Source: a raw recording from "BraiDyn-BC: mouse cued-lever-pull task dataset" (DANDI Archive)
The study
25 mice were imaged over 15 sessions while water-restricted and head-fixed, learning to pull a lever with the right forelimb within 1 s of a tone and hold it for water. Rest and sensory stimulation under anaesthesia were also recorded.

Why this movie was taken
It is one of many task recordings, collected to relate cortex-wide activity to movement and learning; it was not chosen for its content and may be uneventful. Awake female VG1-GC#66 (VGluT1-Cre::Ai162, 152 days), day 15. Wide-field GCaMP6s in excitatory neurons, through intact skull: population calcium, not single cells. Olfactory bulbs top, visual cortex bottom, left hemisphere left. Left panel: blue-excited fluorescence, fixed contrast. Right: blue minus violet dF/F against each pixel's 25th percentile in the clip, -4.8% (black) to +24.6% (white); some blood-flow signal remains on vessels. 199 frames, 0-59.4 s, about 0.3 s each (9 raw frames averaged), so faster changes are blurred. No spatial scale. Tones (0.2 s): 3.9 s (missed), 10.6, 17.8, 27.1, 51.9 s (successful pulls); water 11.2, 18.4, 27.4, 52.5 s. Pulls and licks also occur between trials, often together.

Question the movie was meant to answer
Does activity across the dorsal cortex change around tones, lever pulls, licking and water, and if so where and when?

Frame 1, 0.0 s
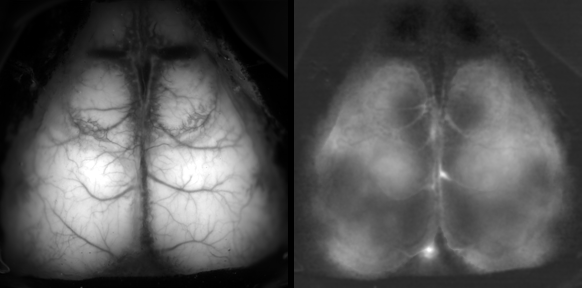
The dorsal cortex here is a sheet of connected areas: frontal motor cortex behind the olfactory bulbs, then limb and face somatosensory cortex, with retrosplenial cortex along the midline and visual cortex at the back. Excitatory neurons carry GCaMP6s, which brightens when spiking lets calcium in, so each patch reports the summed activity of many cell bodies and their processes, smoothed by the sensor's slow decay. In other work, lever pulls and licking engage forelimb and orofacial motor and sensory areas, often on both sides, along with widespread arousal-related activity. The experiment asks how tone, pull, lick and water recruit these areas in a mouse that has had many sessions of practice.

The cortex is already moderately active before the first tone, while the mouse is pulling the lever and licking, as the sensors record from 0.0 to 0.4 s. Calcium is above its low reference level in both hemispheres, most clearly in central patches that probably include limb somatosensory cortex, in anterolateral frontal cortex and at the posterior edge. Medial frontal patches and the parietal and retrosplenial territory are quieter. This near-symmetrical pattern probably mixes limb, mouth and arousal activity, which one frame cannot separate. The brightest spots sit on midline veins and the posterior sinus, so they are probably residual vascular signal rather than neuronal firing.

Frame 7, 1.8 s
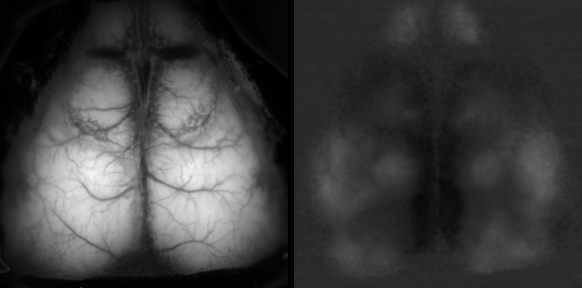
The cortex is coming out of an active episode that no tone triggered, since the first comes at 3.9 s. The recorded pull and licking end by 0.4 s, yet calcium in the limb somatosensory patches and visual cortex climbs until about 0.6-0.9 s, then falls across both hemispheres. By 1.8 s frontal and retrosplenial cortex are darkest, some of it below the reference level. A fall over about a second fits excitatory firing dropping sharply after the movement while GCaMP6s slowly releases calcium; a delayed blood-volume response could deepen it.

The decline is uneven. Lateral somatosensory cortex, probably the whisker region, was among the quieter areas at the start but now stands out on both sides, so whisking may continue. The olfactory bulbs rise from about 0.6 s and partly fade by 1.8 s, perhaps reflecting sniffing, although residual blood signal is possible. The midline vein spots vanish by 0.6 s, as the licking stops and while nearby cortex brightens, so they are not a readout of neighbouring firing.

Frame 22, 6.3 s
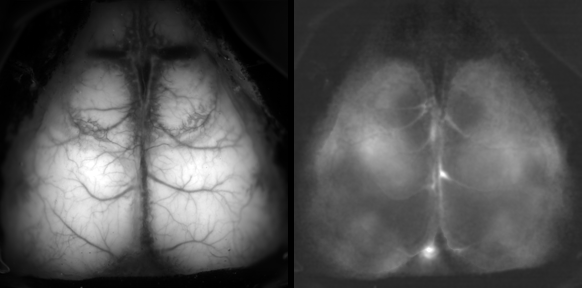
At the missed tone at 3.9 s, the cortex gives a brief, patterned response, then a separate and much broader activation with a late pull about two seconds later. Between 1.8 and 2.4 s activity falls almost everywhere, with visual cortex lowest by 2.7 s. Medial frontal and retrosplenial cortex recover by 3.3 s, before the tone, so that rise is spontaneous. In the 0.3 s that contains the tone, lateral frontal cortex jumps by about 5% and small parietal-visual patches by about 8%, symmetrically, with no pull or lick recorded until 6.0 s. Hearing the tone or an alerting response probably drives this, though one case cannot prove it. Limb somatosensory cortex stays low and frontal signal is gone by 4.5 s, consistent with no pull in time. A weaker posterior rise follows at 5.1-5.4 s.

By 6.3 s both hemispheres are brighter, strongest in the anterolateral part of left limb somatosensory cortex, opposite the right forelimb. The lever and lick sensors record a pull with licking from 6.0 to 6.7 s, which starts in step with this rise. Midline and bridging veins sharpen at the same moment, so vascular change or slight brain motion may inflate the widespread component.

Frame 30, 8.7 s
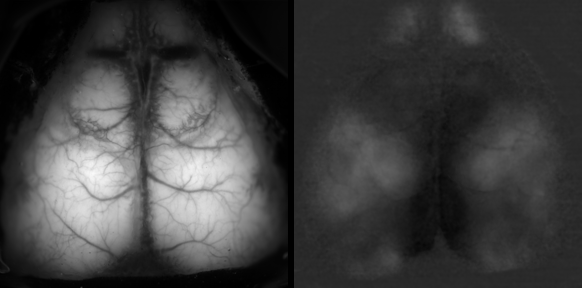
The cortex completes the bout that began with the uncued pull and licking: it starts in frontal and left limb areas, becomes bilateral, and then shuts down from front to back. Frontal cortex peaks at 6.6 s and dims from 7.2 s, while right limb somatosensory cortex rises to match or exceed the left by 7.5 s and medial visual cortex brightens too. The recorded pull and licking stop at 6.7 s, so the later bilateral phase must have another source, such as movement of both sides or the whole body; the load sensor does report above-average movement between 6 and 8 s. The vein signal is gone by 6.9-7.2 s while cortex stays bright, so vascular or motion signal cannot explain most of this activation.

By 8.7 s calcium has collapsed, with retrosplenial and medial frontal cortex lowest and limb and lateral somatosensory cortex fading last, perhaps from lingering sensory feedback. Delayed blood-volume increase may deepen this trough. The olfactory bulbs rise at 7.2 s and stay bright through 8.4 s while cortex falls, much as in the opening episode, so sniffing may accompany the end of these bouts, or a slow vascular response may follow them.

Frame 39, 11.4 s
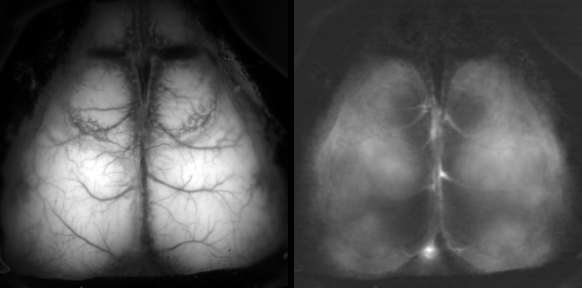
The cortex goes quiet and then, around the first successful trial, switches to broad activity in both hemispheres. Limb somatosensory activity fades by 9.6 s, and by 10.2-10.5 s most areas sit near reference, so this tone arrives in a calm cortex. Visual areas are the exception: small patches flicker on both sides at 9.9-10.2 s, before the tone at 10.6 s, and the left one returns larger at 10.8 s. That earlier flicker makes it unsafe to call the later patch a tone response.

By 11.4 s, just after water, limb and lateral somatosensory, lateral frontal and visual cortex are all bright, while medial frontal and parietal-retrosplenial areas lag. The steep rise begins at about 11.1 s, together with the pull and licking recorded from 11.0 s. Water follows at 11.2 s, so movement probably starts the rise, but reward overlaps it almost at once. Its near symmetry despite a right-forelimb pull suggests that licking, posture and arousal contribute. Midline veins sharpen again as licking starts, probably from slight brain movement or vascular change, inflating some of the signal. The olfactory bulbs, below reference since about 9.3-9.6 s, recover rather than brighten.

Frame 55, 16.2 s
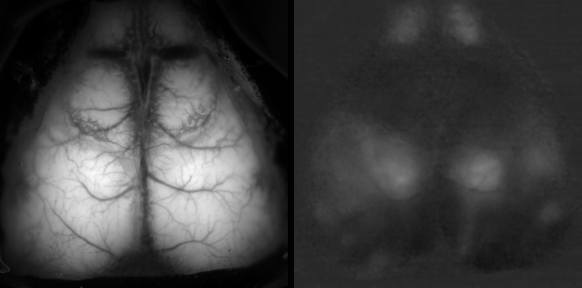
After the first reward, the cortex sustains activity for about four seconds, matching one long pull with licking recorded from 11.0 to 14.4 s, and its focus moves through the limb map. By 12.3 s, about a second after water, left limb somatosensory cortex is brightest, mainly in its anterolateral, probably forelimb, part (about 23% against 14% on the right). That lead opposite the right forelimb was missing at 11.4 s and fits sensory feedback while the lever is held. The right medial limb patch, probably hindlimb cortex, overtakes it by 13.8 s, which suggests added bilateral or postural movement. Frontal areas stay raised to about 15.0 s, perhaps with licking, but medial frontal patches remain low for most of the bout.

At 15.0 s, just after pull and licking stop, left lateral cortex, probably whisker and neighbouring territory, flares to 16-19%, so whisking or face movement may follow drinking. Between 15.3 and 16.2 s the bout ends: frontal, retrosplenial and visual cortex go dark, leaving fading limb patches, with the left focus now posteromedial. The olfactory bulbs rise gradually, peak near 15.3 s and outlast frontal cortex, which fits late sniffing or a slow vascular response. Vein signal persists, fluctuating, until 14.4 s and is lost by 14.7 s, as licking ends; limb activity survives without it.

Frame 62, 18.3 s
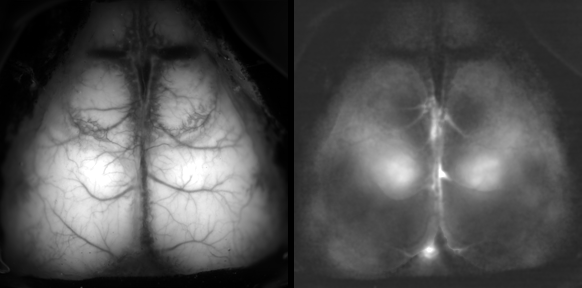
The cortex settles out of the previous bout and is then re-engaged by the second successful trial, this time with activity clearly starting before reward. Limb somatosensory patches and the olfactory bulbs fade through 17.7 s, while retrosplenial cortex recovers faintly from 16.5 s. Visual cortex drops below reference on both sides by 17.4 s, before the tone at 17.8 s, so the tone did not cause this; lower arousal or delayed blood volume might.

At 18.0 s lateral frontal and limb areas brighten while visual cortex is still dark. Licking is recorded from 18.0 s and the pull from 18.2 s, with water not until 18.4 s, so this onset goes with the tone-triggered action and licking ahead of the drop. The late visual recovery further weakens the idea of a visual-area tone response in the first rewarded trial. By 18.3 s both limb patches are strong, the left having gained most, as expected for a right-forelimb pull, while medial frontal patches lag again. Vein signal jumps at the same moment as licking. The brain hardly shifts sideways, so out-of-plane motion or vessel constriction, which other work found to raise fluorescence at locomotion onset (PMC12119086), is more likely and may inflate the global rise.

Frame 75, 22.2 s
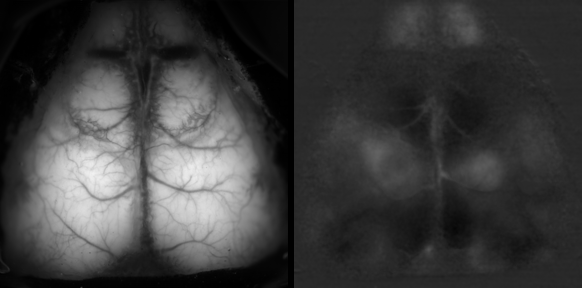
The second reward is followed by about three seconds of sustained cortical activity, which then ends abruptly, as after the first. The medial part of right limb somatosensory cortex, probably hindlimb, overtakes the left and peaks at 18.6-18.9 s, within half a second of water, then stays dominant as the left weakens. This repeats the earlier left-to-right shift but sooner. Being on the same side as the pulling forelimb, it probably reflects left-limb or postural movement while drinking. Vein signal weakens from 19.5 s but lingers until about 20.4 s, much as the recorded pull and licking last to 20.3 s; limb activity outlasts it.

Visual cortex joins late and one side at a time. The left reaches about 12% by 19.5 s, whereas the right matches it only at 21.0 s, after licking has stopped. That fits eye movement, visual input or lingering arousal better than a tone response. Lateral patches, probably whisker cortex, stay comparatively low, so not all body-sensory areas are engaged.

Between 21.6 and 22.2 s most cortex goes dark, with medial frontal and retrosplenial areas below reference and limb patches fading last. So fast a fall suggests that firing stopped together, perhaps with a blood-volume contribution. The olfactory bulbs, rising from 19.2-19.5 s, again outlast it.

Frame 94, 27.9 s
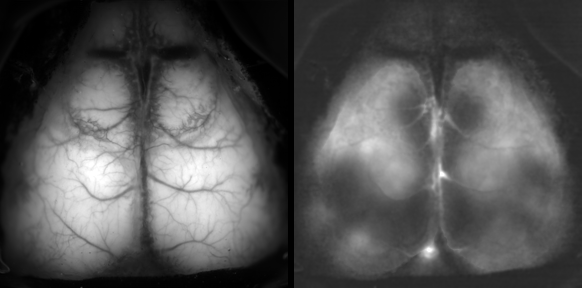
The cortex resumes activity with an uncued pull and licking, passes through its deepest trough so far, and is re-engaged by the third rewarded trial. The darkening at 22.2 s was only a pause: the sensors record a pull with licks from 22.6 to 23.2 s, and by 23.1 s both limb patches and lateral frontal cortex are bright again. By 24.0 s frontal signal is fading while visual cortex peaks on both sides. The olfactory bulbs, dim at 23.1 s, brighten as frontal cortex fades, as in earlier bouts.

At 24.6-25.2 s medial frontal patches, with retrosplenial cortex briefly, stand out faintly while limb and visual cortex sink, as body movement falls to a fifth of its session average. Limb cortex is darkest from about 25.5 to 26.4 s, the left at the floor of the scale. Such a deep, staggered trough suggests that reduced firing combines with residual blood-volume signal, though their shares are unknown.

Right visual cortex starts to rise at 26.4-26.7 s, before the tone at 27.1 s, so the tone did not start it. Pull and licking begin at 27.1 s, and limb and frontal cortex climb from then. By 27.9 s, after water, anterolateral frontal cortex and left forelimb cortex dominate, fitting orofacial movement and right-forelimb use. Medial frontal patches lag again, and sharpened veins suggest that motion or vascular signal inflates the rise.

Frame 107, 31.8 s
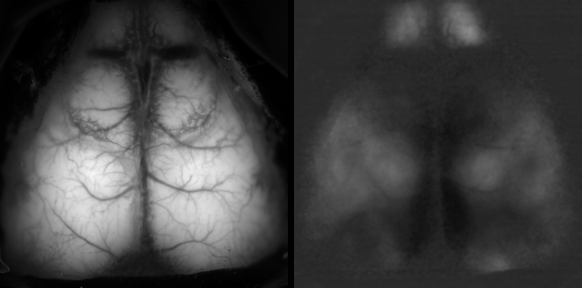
After the third reward, the cortex again sustains activity for about four seconds, while the mouse licks to 30.2 s and pulls in repeated bursts to 31.1 s, then shuts down. By 28.5 s, about a second after water, left limb cortex is strongest, especially its anterolateral, probably forelimb, part, consistent with feedback from the right limb as the lever is worked. Left medial frontal cortex, usually quiet in these bouts, briefly reaches about 10% at 28.5-28.8 s, twice the right, so motor planning areas on the side controlling the limb may join. The medial, probably hindlimb, patches are nearly matched from 28.5 s, but the left forelimb lead lasts to about 31.5 s, so the earlier left-to-right shift is not a fixed sequence. Frontal cortex fades from 28.2 s, while visual and whisker territory brightens briefly at 30.9-31.5 s, perhaps with a late movement or arousal change. By 31.8 s retrosplenial cortex is below reference, and only limb and lateral patches remain, weakly.

The olfactory bulbs brighten by 29.1 s, dip slightly at 30.3 s and rise to their peak at 31.2-31.8 s as cortex shuts down. They stay visible while vein signal briefly returns at 30.0 s, so the two do not exclude each other. Sniffing remains plausible, with a vascular contribution possible.

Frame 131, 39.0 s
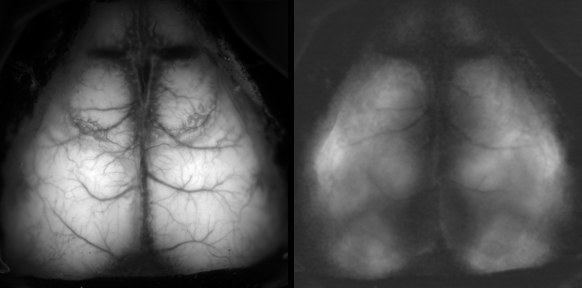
Without any tone, the cortex passes from a trough through midline-led onset into two movement bouts. The post-reward bout ends in a trough at 32.7-33.9 s, while body movement is well below average. At 34.2 s retrosplenial, medial frontal and posterolateral areas brighten on both sides while limb cortex is still below reference. Licking is recorded from 34.2 s and the lever pull from 34.4 s, so this midline burst accompanies movement onset rather than continued stillness, and it leads limb cortex by about 0.3-0.6 s. Preparation, arousal or the first mouth movements could drive it. Such spatial opposition argues against a purely global blood or motion signal.

By 35.4 s limb and lateral frontal cortex have taken over and medial frontal cortex is dark, as expected during the pull. At 36.6 s most cortex is below reference, visual and retrosplenial areas lowest, while the bulbs persist; posterior visual patches, mainly the right, lead the recovery at 37.2-37.8 s.

Right limb and anterolateral areas rise from 38.1-38.4 s, just before the pull and licking recorded at 38.6-39.1 s. By 39.0 s anterolateral cortex, probably orofacial or whisker territory, is strongest, with frontal, limb and visual cortex also active. Medial frontal cortex now participates more than in most bouts; licking with whisking or general arousal could explain this, while retrosplenial cortex stays low.

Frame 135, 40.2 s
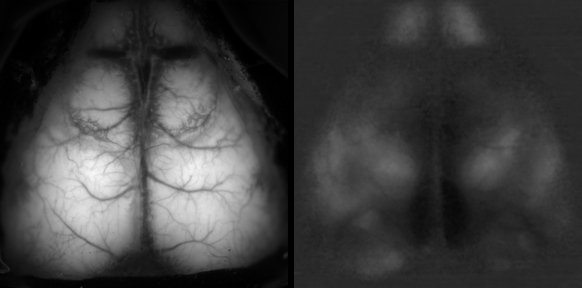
The cortex ends this uncued bout quickly, with firing probably dropping in most areas together. The recorded pull and licking stop at 39.1 s. Activity peaks around 39.3 s, when anterolateral cortex, probably orofacial or whisker territory, is strongest on both sides and limb cortex has also brightened. It holds to 39.6 s, then most of the signal is lost within about 0.6 s. That is fast for GCaMP6s, whose calcium signal normally outlasts spiking, so blood-volume change or imperfect correction probably steepens the fall.

Frontal and visual cortex fade most completely, while limb patches and weaker lateral areas persist, as after earlier bouts, perhaps from lingering sensory feedback. Retrosplenial cortex, never strongly recruited here, sinks well below reference, consistent with its opposition to limb areas late in movement bouts.

The olfactory bulbs brighten by 39.6 s, while cortex is still active, and remain bright at 40.2 s. The veins show almost no extra signal at this time, so whatever brightens the veins at movement onset does not by itself brighten the bulbs. Sniffing or a slower vascular response remains possible.

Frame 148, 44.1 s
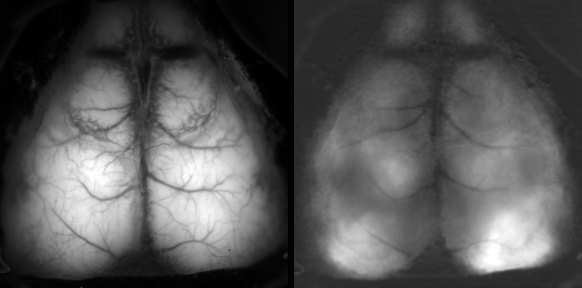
The cortex goes from a deep trough to a strong uncued activation that ends up centred on visual cortex. At 40.8 s visual areas are far below reference on both sides. Left parietal-visual cortex recovers first, at 41.4-41.7 s, and medial frontal patches follow by 42.0 s, while limb cortex and right visual cortex stay dark. Body movement is near its minimum, so this early midline activity belongs to a still mouse. Retrosplenial cortex rises from 42.3 s and jumps at 42.9 s with a broad activation, as the lever pull (42.8-43.7 s) and licking (from 42.9 s) begin. Limb and lateral frontal cortex dominate at 43.5 s as medial frontal cortex lags. This repeats the midline-to-limb switch at 34.2-35.4 s.

By 44.1 s visual cortex is brightest on both sides, especially the right, which had been slowest to recover. No tone occurs, and pulling and licking have all but stopped, so arousal, eye movement or changed visual input may drive it. Probable whisker cortex stays comparatively low, arguing against uniform recruitment. Bridging veins now look dark and the bright sinus spot has gone as licking ends, so vascular or motion signal is changing too, but it would not readily explain such a localized visual peak.

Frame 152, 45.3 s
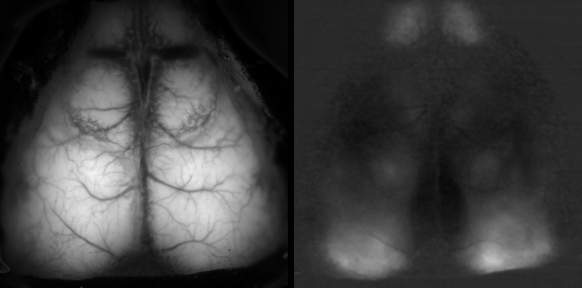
The cortex shuts this uncued bout down from front to back, with visual cortex the last to fade. Right visual cortex peaks at 44.4 s while frontal, limb and lateral areas are already weakening, so the posterior peak is not just part of a global rise. By 45.3 s frontal and lateral cortex are at or below reference and limb patches are barely visible, whereas earlier bouts usually left limb patches fading last. Visual input, eye movement or lingering arousal could explain this, but its higher peak also gives GCaMP6s calcium further to decay. The left-right difference narrows as both sides fall.

Retrosplenial cortex was moderately active at 44.1 s, fades from 44.7 s and is below reference by 45.3 s, beside still-active visual cortex. This sharply bounded contrast suggests a regional loss of firing, although blood-volume change may deepen it.

The olfactory bulbs brighten by 44.4-44.7 s and outlast frontal cortex again, consistent with sniffing late in a bout but still not proof of it.

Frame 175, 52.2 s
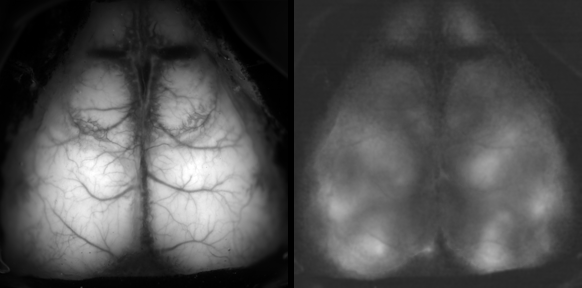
The left visual cortex fires a sudden, isolated burst, the cortex then passes through another uncued bout and a midline state, and the fourth successful trial re-engages it. At 45.6 s both visual areas have nearly faded. By 45.9 s the left leaps from about 5% to at least 24%, the strongest left visual signal in the clip, while the right shows only a narrow lateral band. It fades over about a second. No pull, lick or tone occurs. In mice the contralateral eye dominates primary visual cortex and the ipsilateral eye drives only its binocular part (PMC4144898), so input or a sudden change at the right eye would fit; a small jolt of the brain at that moment hints at a twitch.

Limb and lateral frontal cortex rise with a pull and licks at 47.7-48.3 s and fall by 49.5 s, with right visual cortex but little of the left.

From 50.7 s retrosplenial and medial strips brighten against dark limb cortex while the mouse is nearly still and the bulbs are below reference. Posterolateral patches, perhaps including auditory cortex, and visual areas brighten at 51.3-51.6 s, before the tone at 51.9 s, so the tone did not start them. By 52.2 s, as licking and then the pull begin, limb areas join before water. Right limb cortex exceeds the left from 51.6 s, so left-limb or postural adjustment probably contributes.

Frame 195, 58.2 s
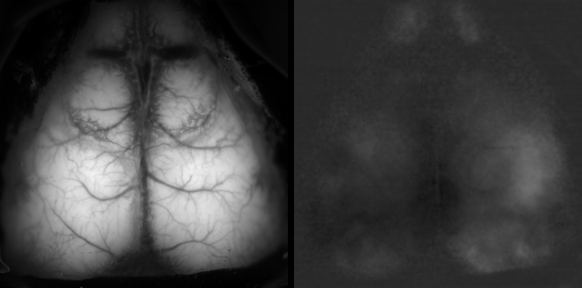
The cortex follows the fourth reward with another sustained bout of about four seconds, but this one ends lopsidedly. The sensors record one long pull from 52.3 to 55.3 s with licking almost throughout. At 52.8 s, about 0.3 s after water, right limb cortex peaks near 25%, most intensely in its anterolateral, probably forelimb, part. This again suggests left-limb or postural movement alongside the right-forelimb pull, though bright veins show that vascular or motion signal adds to it. Both limb patches are nearly matched from 54.3 to 56.1 s with the veins faint, and body movement reaches 2.5 times its session average at 54-56 s. Lateral frontal cortex stays active, perhaps with licking, while medial frontal patches remain low.

By 57.3 s limb and frontal signal has collapsed, and retrosplenial and left visual cortex are below reference, yet right visual and lateral cortex stay active. At 58.2 s a right lateral patch, probably whisker cortex, is strongest. Left-sided whisking or touch could explain this; such one-sidedness argues against a purely global blood or arousal change. The olfactory bulbs, weak at 53.1 s, again outlast frontal cortex but are fading by 58.2 s.

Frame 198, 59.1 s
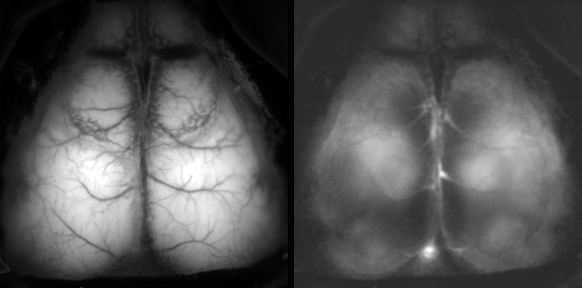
The cortex launches another uncued bout, about seven seconds after the last tone, and the one-sided activity of the previous moment becomes bilateral as the mouse licks from 58.7 s and pulls from 58.8 s. Right lateral cortex, probably whisker territory, still leads at 58.5 s while frontal cortex begins to rise. By 58.8 s limb cortex has overtaken it on both sides at nearly the same strength (about 13%), and by 59.1 s a distinct medial patch, probably hindlimb cortex, has emerged in the right limb area. The lack of a left lead despite a right-forelimb pull fits whole-body or postural movement, perhaps with licking through the lateral frontal areas.

Medial frontal patches lag again and retrosplenial cortex stays low, so limb activation need not follow the midline state seen before some earlier bouts. Visual cortex rises only modestly. Veins and the posterior sinus brighten with this onset, so brain motion or vascular signal probably inflates the widespread rise, including the diffuse bulb signal, but not the separate limb patches.

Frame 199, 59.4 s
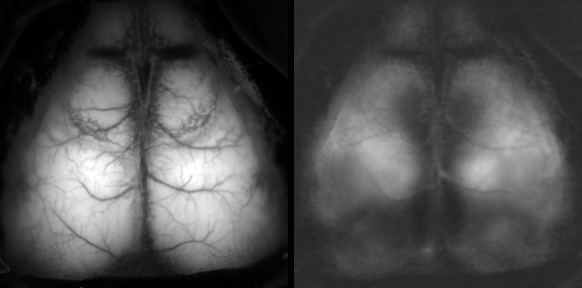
The cortex keeps its limb areas engaged as the recording ends, while its posterior areas drop back. Both limb patches stay bright at similar strength, and the right medial patch, probably hindlimb cortex, stands out more sharply than its left counterpart (about 16% against 12%), as expected if posture or both sides of the body are involved. Lateral frontal and anterolateral cortex remain raised, perhaps with licking or whisking, and medial frontal patches stay low.

Midline vein and sinus signal largely disappears within 0.3 s, just as the recorded pull and licking stop at 59.3 s. This ties it to the movement itself, through brief brain motion or a rapid change in the vessels. The limb activity survives it, so it is probably neuronal. Visual cortex loses its modest rise on both sides as the veins fade, so part of that rise may have been artefact, and retrosplenial cortex falls back to about reference. The bulb signal persists without the veins, so whatever brightens the veins does not explain it either.

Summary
Excitatory neurons across the dorsal cortex work as linked areas whose summed calcium rises and falls in bouts lasting seconds. Nearly every broad bout goes with lever pulling and licking recorded by the sensors. Limb somatosensory and lateral frontal cortex activate together on both sides, starting as movement begins and peaking about 0.6-0.9 s later, while medial frontal patches often lag and retrosplenial cortex falls. Activity rose around all four rewarded trials (11.1-11.4, 18.0-18.3, 27.3-27.9 and by 52.2 s), continued for about three to four seconds, then fell. The missed tone at 3.9 s was met by a brief, symmetrical lateral frontal and parietal-visual rise. Uncued pulls with licking brought similar bouts near 6.3, 23.1, 35.4, 39.0, 43.5, 48.6 and 58.8 s. Midline areas brightened while limb cortex stayed low, in a still mouse (42.0-42.6, 50.7-51.3 s) and at a movement's start (34.2 s). Visual cortex sometimes acted separately, peaking on both sides at 44.1-44.4 s and bursting on the left alone at 45.9 s. The movie ended with both limb areas active. Vascular signal and brain motion probably inflated some onsets and deepened some troughs.

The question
Partly. Activity changes around successful trials: limb and lateral frontal cortex rise on both sides with pulling and licking (11.1, 18.0, 27.3, 52.2 s) and stay raised while these continue. At 18.0 and 52.2 s the rise precedes water, so reward cannot have started it. Limb signal averages peak at about 15-19% in rewarded trials and 9-16% in uncued bouts, and forelimb activity tracks body movement closely (correlation about 0.86), so movement and arousal are the main correlates. Left limb cortex, opposite the pulling limb, leads at 12.3 and 28.5 s, but the right leads at 18.9 and 52.8 s. The best candidate tone response is the frontal and parietal-visual jump at 3.9 s, about two seconds before any pull or lick, but it is one example and did not recur clearly at the other tones. Posterior rises near 27.1 and 51.9 s began before the tone. Pulls and licks almost always coincide here, so with four rewarded trials and 0.3 s averaging, their contributions and that of water cannot be separated.

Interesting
1. The olfactory bulbs brighten late in bouts, about 1.5 s behind licking, and outlast frontal cortex (8.4, 15.3, 31.8, 45.3 s). The delay is secure, and a similar one appears in another session and another mouse. The cause is not: sniffing or a slow vascular response would both fit. Recording nasal airflow, with a calcium-insensitive fluorophore as control, would test it.

2. Retrosplenial and medial frontal cortex can be active while limb cortex is low, then give way to limb activity. At 50.7-51.3 s the mouse is nearly still, but at 34.2 s the burst coincides with the first licks, so this pattern may mark preparation or movement onset as well as rest. I am moderately confident of the opposition, less so of its meaning, since the 58.8 s bout began without it. Aligning many bouts to body video and pupil size would test it.

3. Left visual cortex jumps to at least 24% within 0.3 s at 45.9 s, with only a lateral band active on the right and no pull, lick or tone. Mostly contralateral activation with a weak ipsilateral band would fit a change in input to the right eye. The event and its one-sidedness are clear, the cause is a guess. Eye video, with recordings in darkness and in light, would help distinguish visual input from internally generated activity.

